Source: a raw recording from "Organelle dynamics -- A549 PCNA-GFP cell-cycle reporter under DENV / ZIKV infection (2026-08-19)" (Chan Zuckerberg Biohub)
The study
A549 human lung adenocarcinoma cells, endogenously tagged with PCNA-GFP, were left uninfected (well B2) or infected at MOI 5 with Dengue virus (B3) or Zika virus (B4), 25 fields each, and imaged live in 3D on the mantis correlative label-free and light-sheet microscope. 70,000 cells were seeded per well.

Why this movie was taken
It is one of the uninfected control fields, for comparison with the infected wells; it was not chosen for any particular event. Left: PCNA-GFP (white), a cell-cycle reporter that marks DNA replication foci in S phase. Right: label-free phase of the same field, one plane. 67 frames, 30 min apart, from 5 h to 38 h after the other wells were infected; 0.227 µm per pixel. Fluorescence is a projection that may miss part of the cells' depth, reduced in size, at gamma 0.55 and fixed contrast, so grey level is not proportional to intensity and the brightest parts can saturate. Bleaching, drift and focus are uncorrected. No channel reports infection; virtual-stain channels are not shown. Fields of one well can overlap, so they are not independent replicates.

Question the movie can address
How do the PCNA signal, the cell cycle and cell appearance behave over time without added virus?

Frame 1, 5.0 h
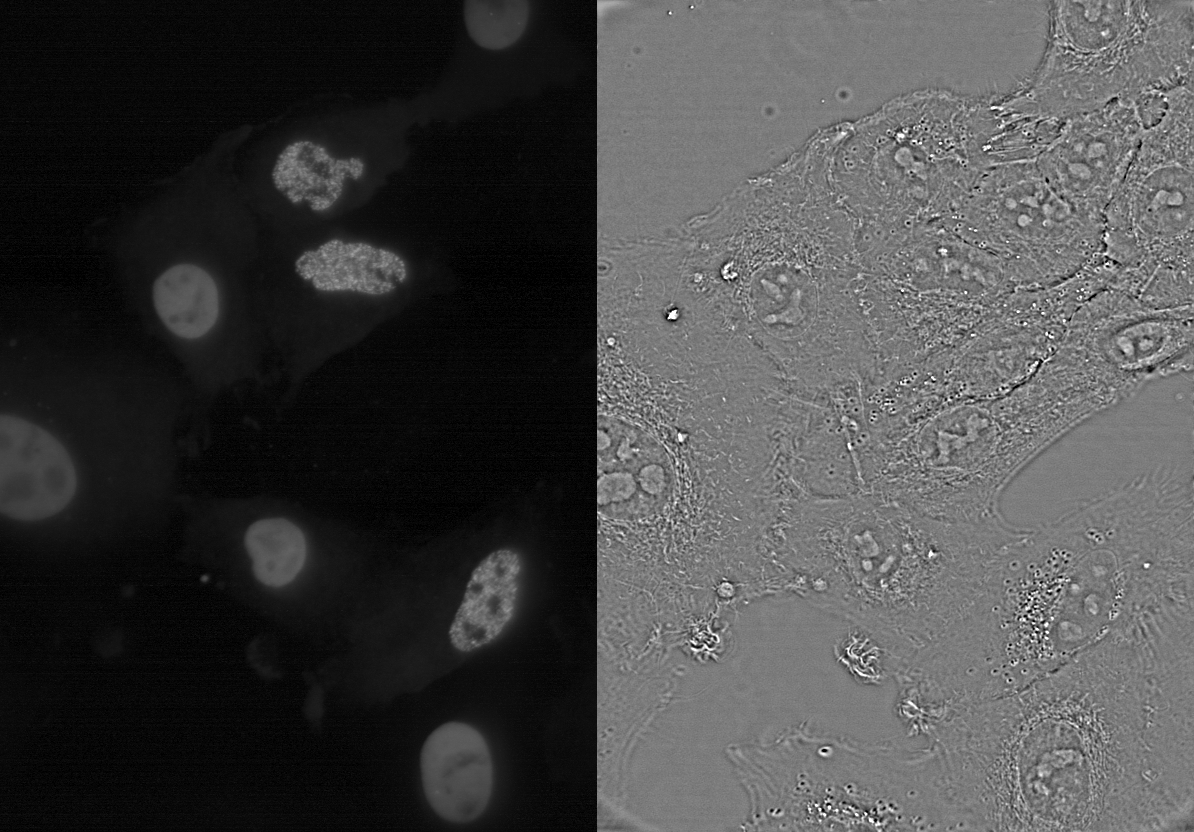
These are A549 lung epithelial cells, spread in a flat, partly confluent sheet with open substrate at its edges. PCNA is the sliding clamp that encircles DNA and holds polymerases at replication forks. It is known to be diffuse in the nucleoplasm in G1 and G2, and to gather in S phase into foci that are many and fine early, then perinuclear or perinucleolar, then few and large late. Without added virus, this well shows how that cycle runs under the imaging conditions, the baseline for judging Dengue or Zika effects.

The population is asynchronous. Of eight nuclei with clear PCNA-GFP, three are replicating DNA: fine foci fill their nucleoplasm and spare the nucleoli, suggesting early to mid S phase. One of these has a lobed, budded outline. The other five hold diffuse PCNA with dark nucleoli, so they are in G1 or G2, which a single frame cannot separate.

Several phase-visible nuclei in the crowded group have almost no PCNA-GFP. They probably lack the tag or express little PCNA, as quiescent cells can, although the limited projection depth may contribute. The cells look well attached, with prominent nucleoli and granular cytoplasm; one carries a dense cluster of perinuclear droplets or vesicles, perhaps lipid. No cell is visibly in mitosis.

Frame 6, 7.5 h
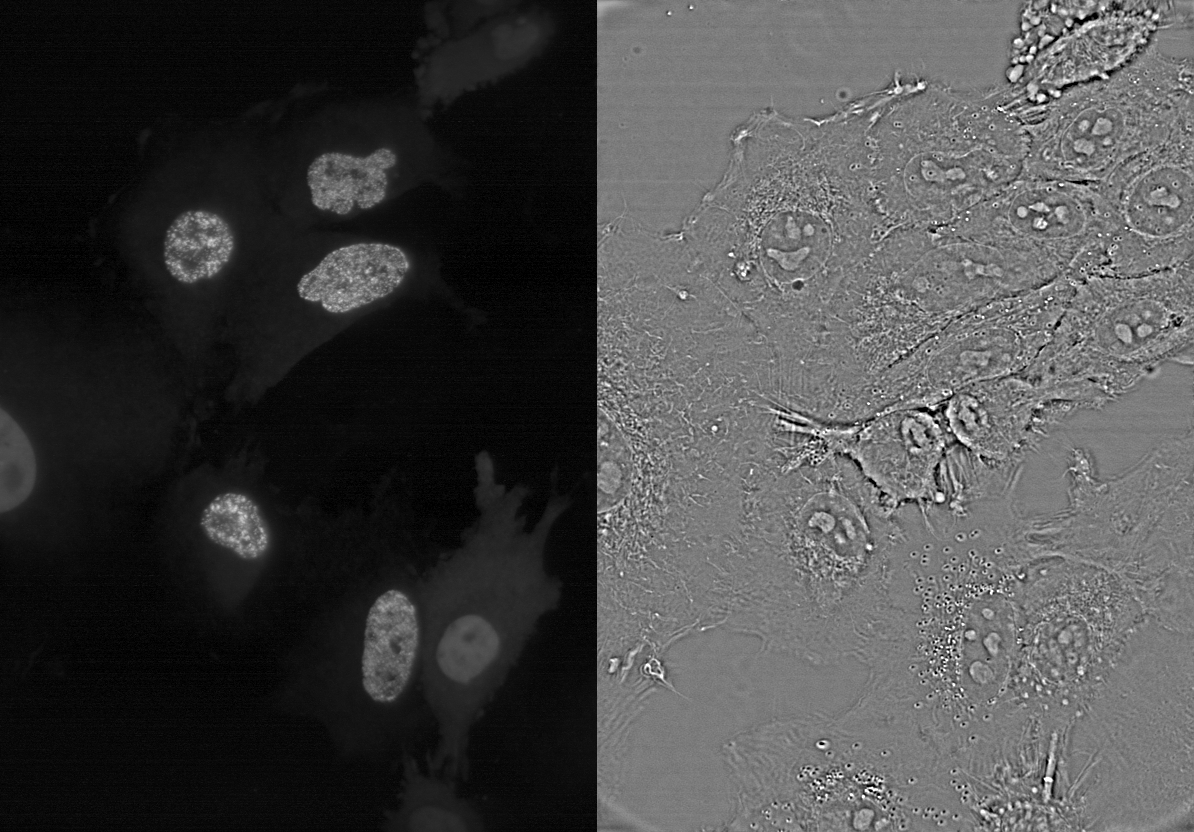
The population is cycling actively, and time now separates the diffuse nuclei that a single frame could not. Two were in late G1: their uniform PCNA broke into replication foci, one from about 6.0 h, the other between 6.5 and 7.0 h. Such fast loading fits many origins firing together at S-phase entry. Two others were in G2. One rounded up by 5.5 h, split by 6.0 h and respread; its PCNA dispersed, as expected after nuclear envelope breakdown, then returned to a smooth daughter nucleus, now in G1. The cell at the upper edge had PCNA spread through its whole contracting body by 6.5 h, so its envelope had broken down; it was a ball at 7.0 h and is now blebbing while PCNA begins to reconcentrate in one nucleus. It is probably leaving mitosis, although its sister is not clear. The large nucleus remains diffuse and unresolved.

The three earlier S-phase cells are still replicating.

A cell without visible PCNA-GFP also divided, with a chromosome plate at 7.0 h and two small nuclei by 7.5 h. For that cell, lack of tag is likelier than the quiescence I suggested.

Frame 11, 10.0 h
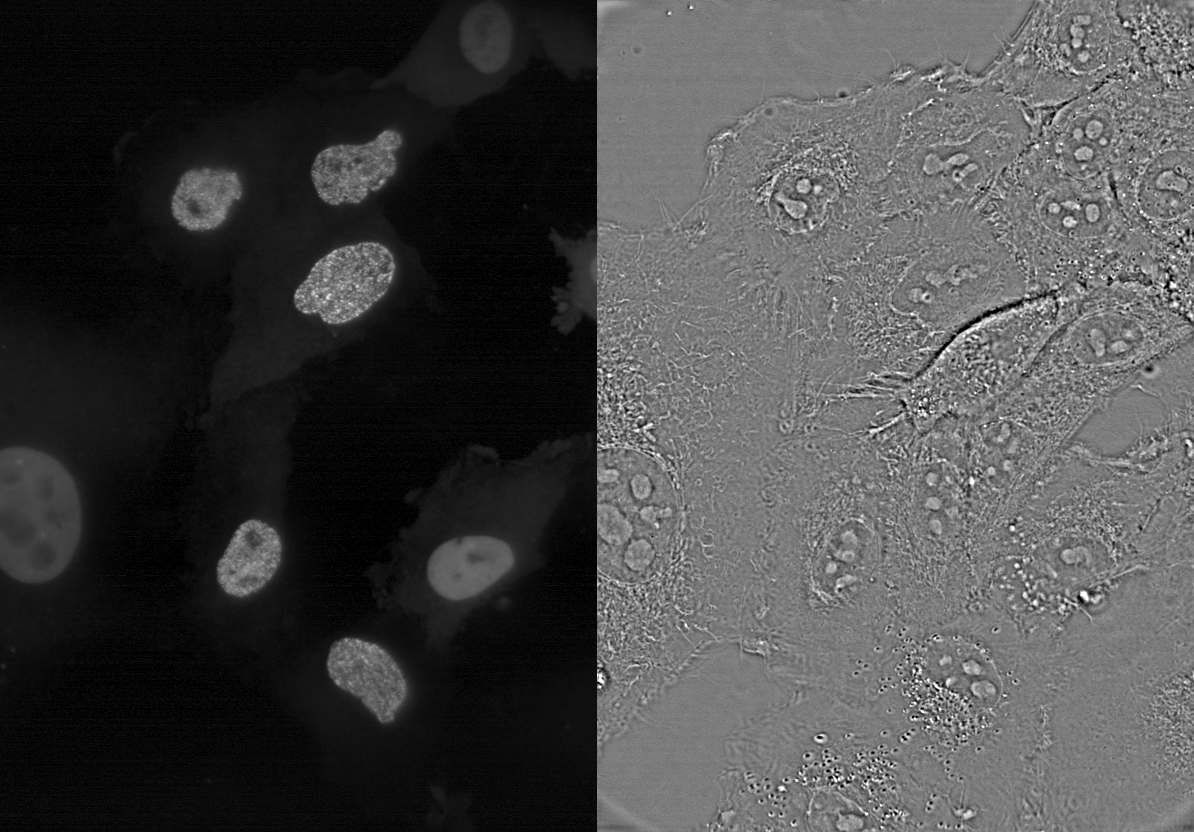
Five nuclei are still copying DNA while the cells that divided earlier rebuild as G1 cells. All five keep many PCNA foci, and none shows the few large foci of late S phase. The three that were replicating at 5.0 h have therefore held S phase for at least 5 h, in keeping with an S phase that usually lasts many hours. In the small lower nucleus, clumped foci become more evenly spread, probably as new replicons fire.

The newborn G1 nucleus enlarges and its diffuse PCNA brightens, probably through continued import and chromatin decondensation. The upper-edge cell regained a smooth PCNA nucleus by about 8.0–8.5 h and is now spread, which supports mitotic exit. The two daughters lacking visible PCNA-GFP flattened within about 30 min, then showed distinct nucleoli.

The large nucleus stays diffuse, still G1 or G2. Beside the daughters, another cell without visible PCNA-GFP is probably entering mitosis: at 9.5 h its nucleoli and nuclear outline have given way to coarse granules, likely condensing chromosomes, and at 10.0 h it contracts on retraction fibres.

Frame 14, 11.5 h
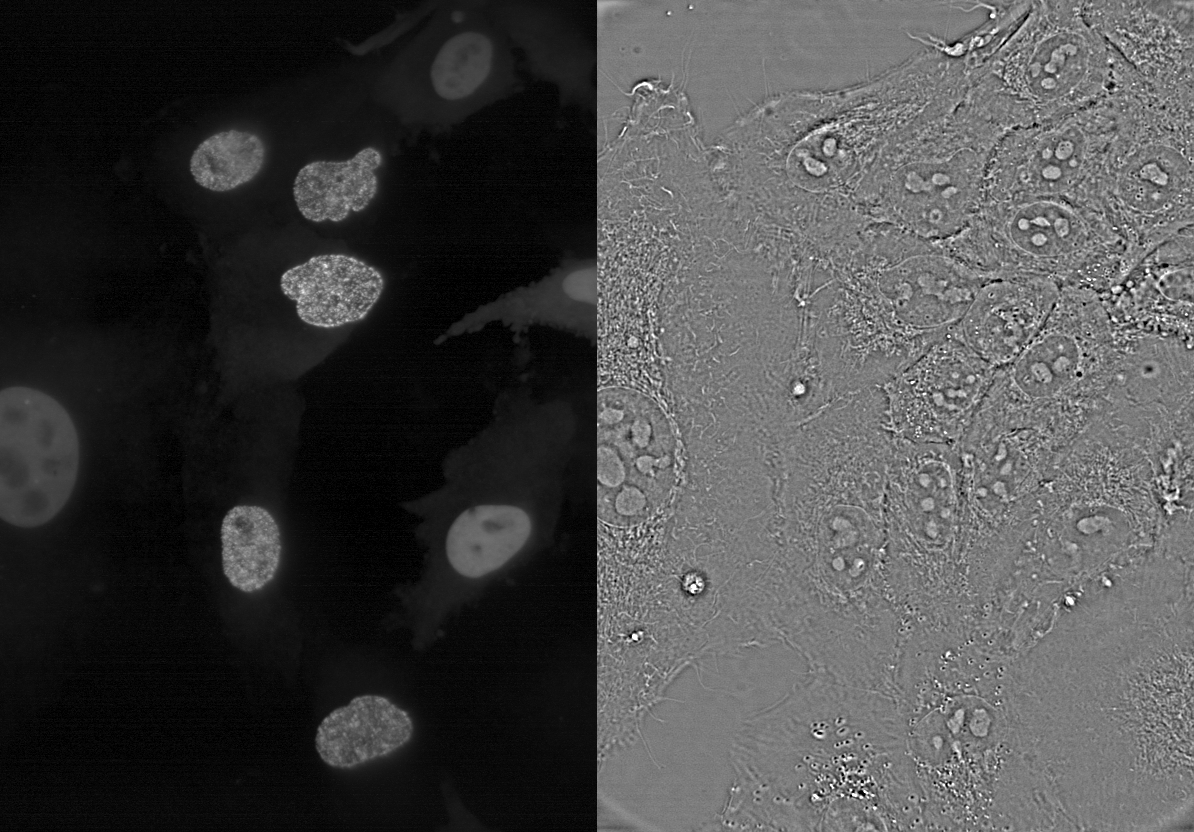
A second cell without visible PCNA-GFP has divided. The cell that lost its nucleoli and contracted had flattened by 10.5 h, and from 11.0 h two small nuclei sit where one had been, their nucleoli sharpening by 11.5 h. It passed through mitosis without becoming a tall ball, as crowded or well-spread cells can, and with no PCNA-GFP to report envelope breakdown only the nuclei reveal it.

Replication continues without a phase change: all five S-phase nuclei still carry many PCNA foci, and none has reduced them to the few large foci of late S. Replication has now lasted at least 6.5 h in the three cells first seen in S phase, and about 5 h in the two later entrants. The bottom nucleus shifts between coarser and finer foci as it turns and loses its tapered end, so I would not read that as a step through S phase.

The lower-right newborn G1 nucleus rounds slightly but keeps smooth PCNA, with no sign of origin firing. The large nucleus is also still diffuse. The free edges stay motile: one ruffles at 10.5 h, and the right-edge cell extends a long process by 11.5 h, probably actin-driven.

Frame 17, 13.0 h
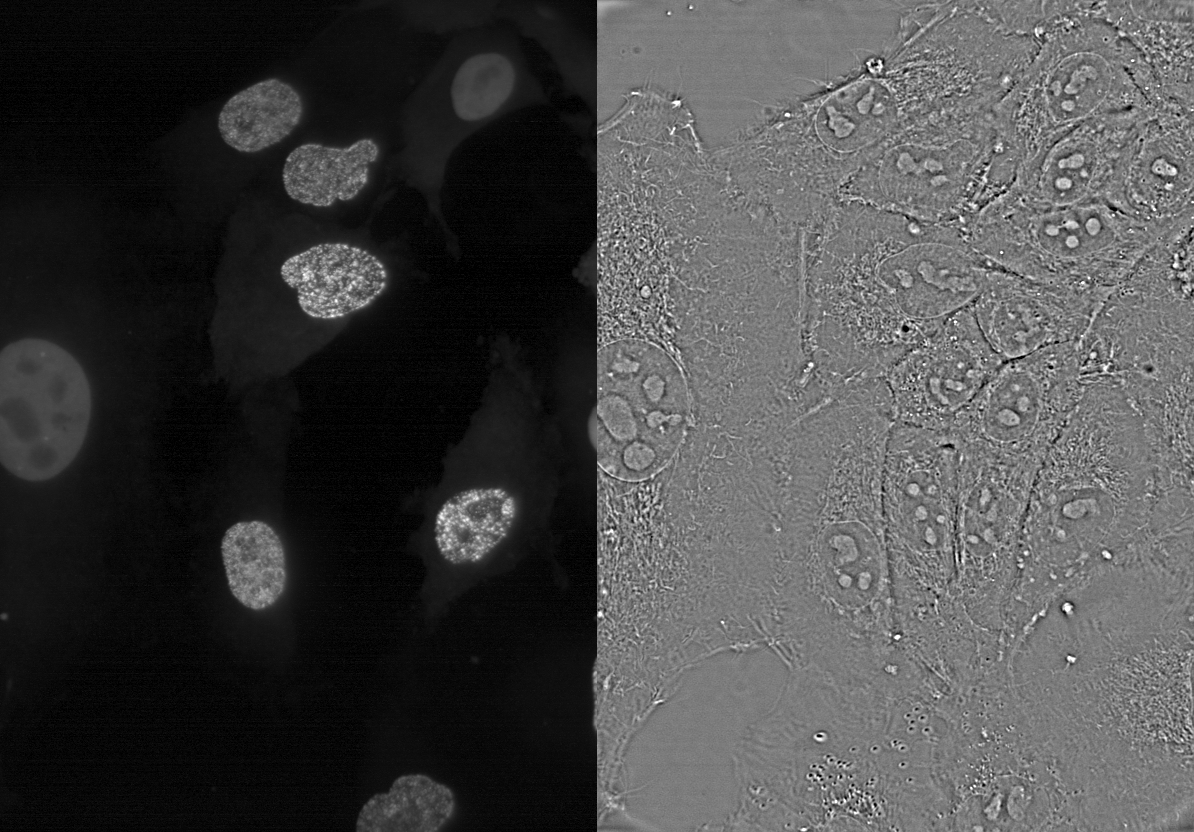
The lower-right daughter cell has left G1 and begun copying its DNA. Its PCNA is still smooth at 12.5 h, but by 13.0 h it has gathered into bright foci around the nucleoli, so replication clamps loaded onto chromatin within about 30 min. Counting from its split at about 6.0 h, this G1 lasted roughly 6.5–7 h. The foci are coarser than the fine early-S pattern, but this switch from smooth PCNA in a recently divided cell still favours S-phase entry, with the first origins probably firing in clusters; repair foci are a less likely alternative.

The five earlier S-phase nuclei keep replicating, now for at least 8 h in the three first seen in S. The central one holds somewhat more distinct foci, including along its rim, which hints at mid S. The upper-edge and large nuclei stay diffuse.

The cells remain motile: the right-edge cell pulls out of the field, the upper-edge cell draws out a thin process, and the bottom cell migrates toward the field edge.

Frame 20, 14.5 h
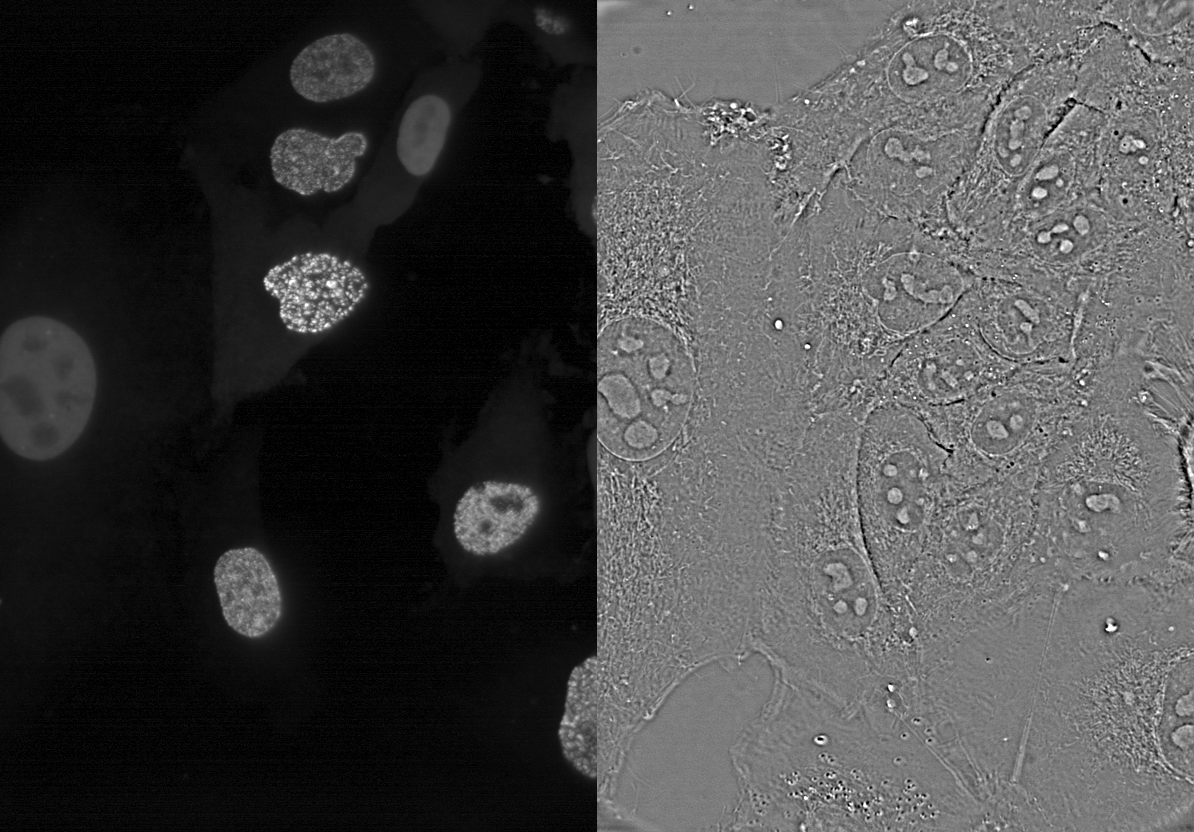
The central cell is moving further through S phase. Over 1.5 h its PCNA leaves the fine, crowded pattern and gathers into fewer, brighter, well-separated foci, many along the nuclear rim, with darker nucleoplasm between them. This strengthens the earlier hint of mid S: replication is probably shifting from early-firing euchromatin to peripheral and perinucleolar heterochromatin, where forks cluster. The foci are still too numerous for clear late S.

The lower-right daughter changes the other way: its coarse foci become finer and more evenly spread as the nucleus enlarges. PCNA stays on chromatin, so S-phase entry holds and transient repair is less likely; more origins are probably firing across euchromatin.

The upper-edge cell has moved into the crowded group, its nucleus elongating and following its process, but PCNA remains smooth about 7 h after mitosis, probably still G1. The large nucleus is also diffuse. The bottom replicating cell has left the field, while nuclei with foci enter at the right edge and the upper-right corner.

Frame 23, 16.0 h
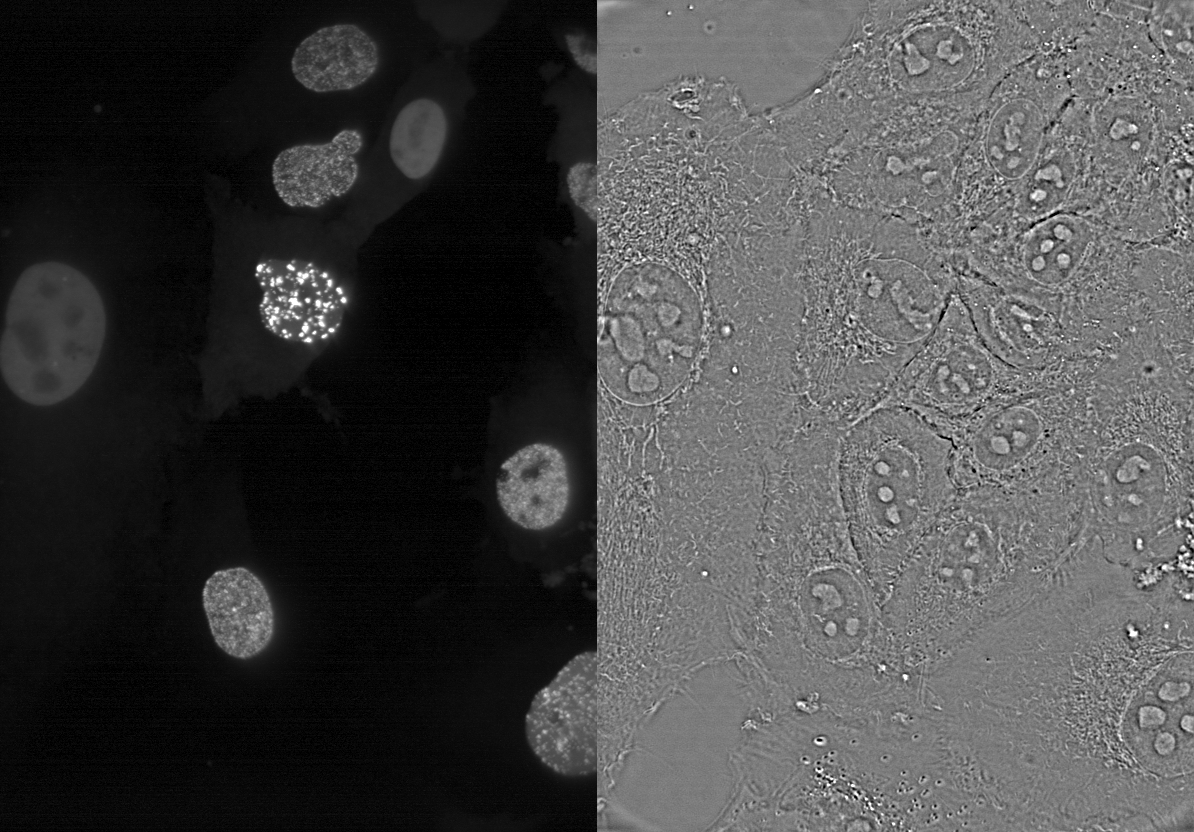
The central cell has reached late S phase. Its many separate PCNA foci at 14.5 h coarsened through 15.5 h and by 16.0 h were fewer, larger and very bright, at the nuclear rim and inside, with darker nucleoplasm between them. Forks are probably now concentrated in late-replicating heterochromatin, where neighbouring replicons share one focus. This cell was already replicating at 5.0 h, so its S phase has lasted at least 11 h, and the earlier mid-S reading holds.

The lower-right daughter, about 3 h into S, keeps evenly spread, finer foci around clear nucleoli, supporting sustained replication over transient repair. The upper two nuclei and the small lower one still hold many fine foci; a few brighter spots in the last are too slight to call a phase change. The upper-edge cell remains smooth about 8.5 h after mitosis, probably in G1, and the large nucleus stays diffuse.

At the right edge, a cell with diffuse PCNA rounds at 15.0 h, and blebs appear there by 16.0 h. It may be dividing or dying, but the field cuts it off.

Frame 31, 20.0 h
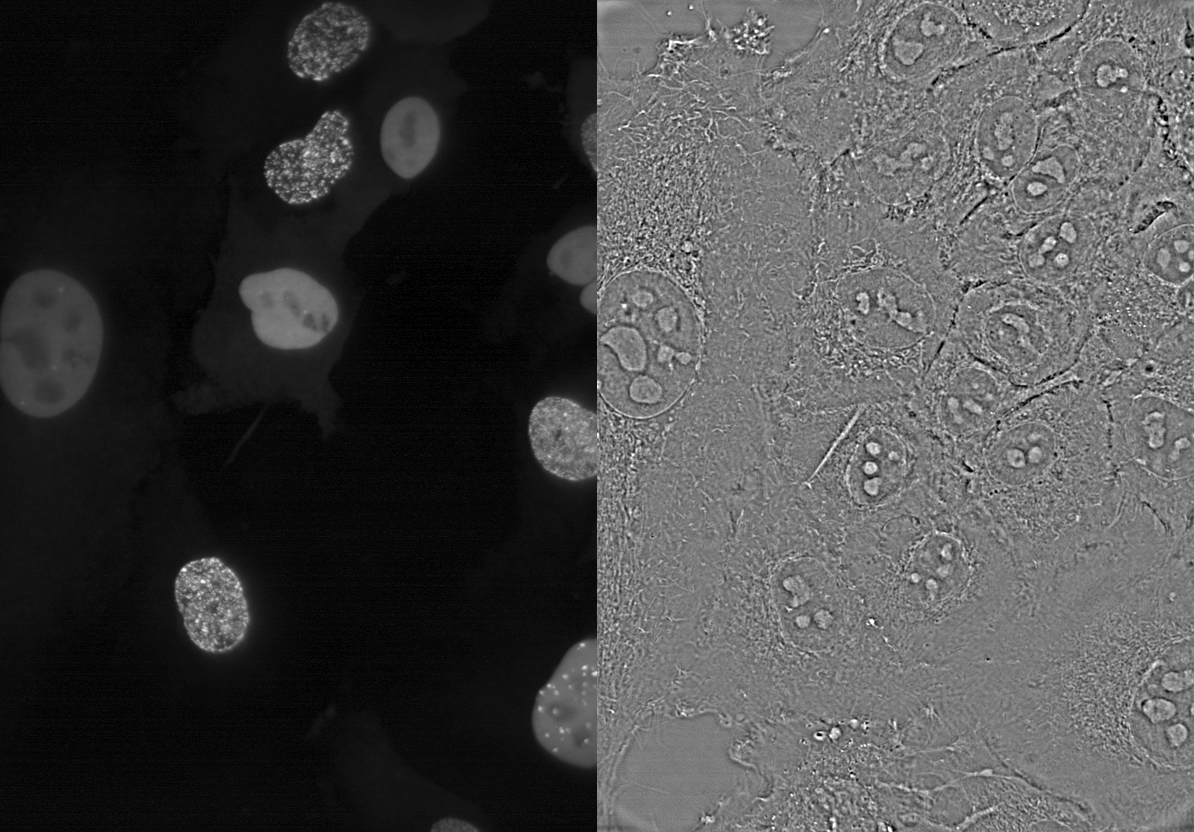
The central cell has finished copying its DNA and entered G2. Its large late-S foci were bright at 16.0 h; by 16.5 h PCNA filled the nucleoplasm with only a few small specks left, and these were almost gone by 17.5 h. The last forks probably terminated nearly together, and the clamps were unloaded into the soluble pool. It has not rounded after about 3.5 h. The large replicating nucleus at the lower right edge follows: its foci thin to scattered, bright spots over diffuse PCNA, so it is probably ending S phase.

The upper two nuclei and the small lower one now show more distinct foci, especially the budded one, suggesting mid S. The budded nucleus has replicated for at least 15 h, and the other two for about 13–14 h since their observed entries. The central cell may have begun before the recording, so its earlier finish does not by itself show a faster S phase. The lower-right daughter still replicates at 7 h.

The upper-edge cell stays smooth about 12.5 h after mitosis, so its G1 is long or it is quiescent. The large nucleus, diffuse for 15 h apart from a few fixed pinpoint spots, is likewise probably in prolonged G1 or G2, or arrested. At the bottom edge, an untagged cell contracts on retraction fibres at 19.5 h and has respread by 20.0 h; it may have divided, but the field cuts it off.

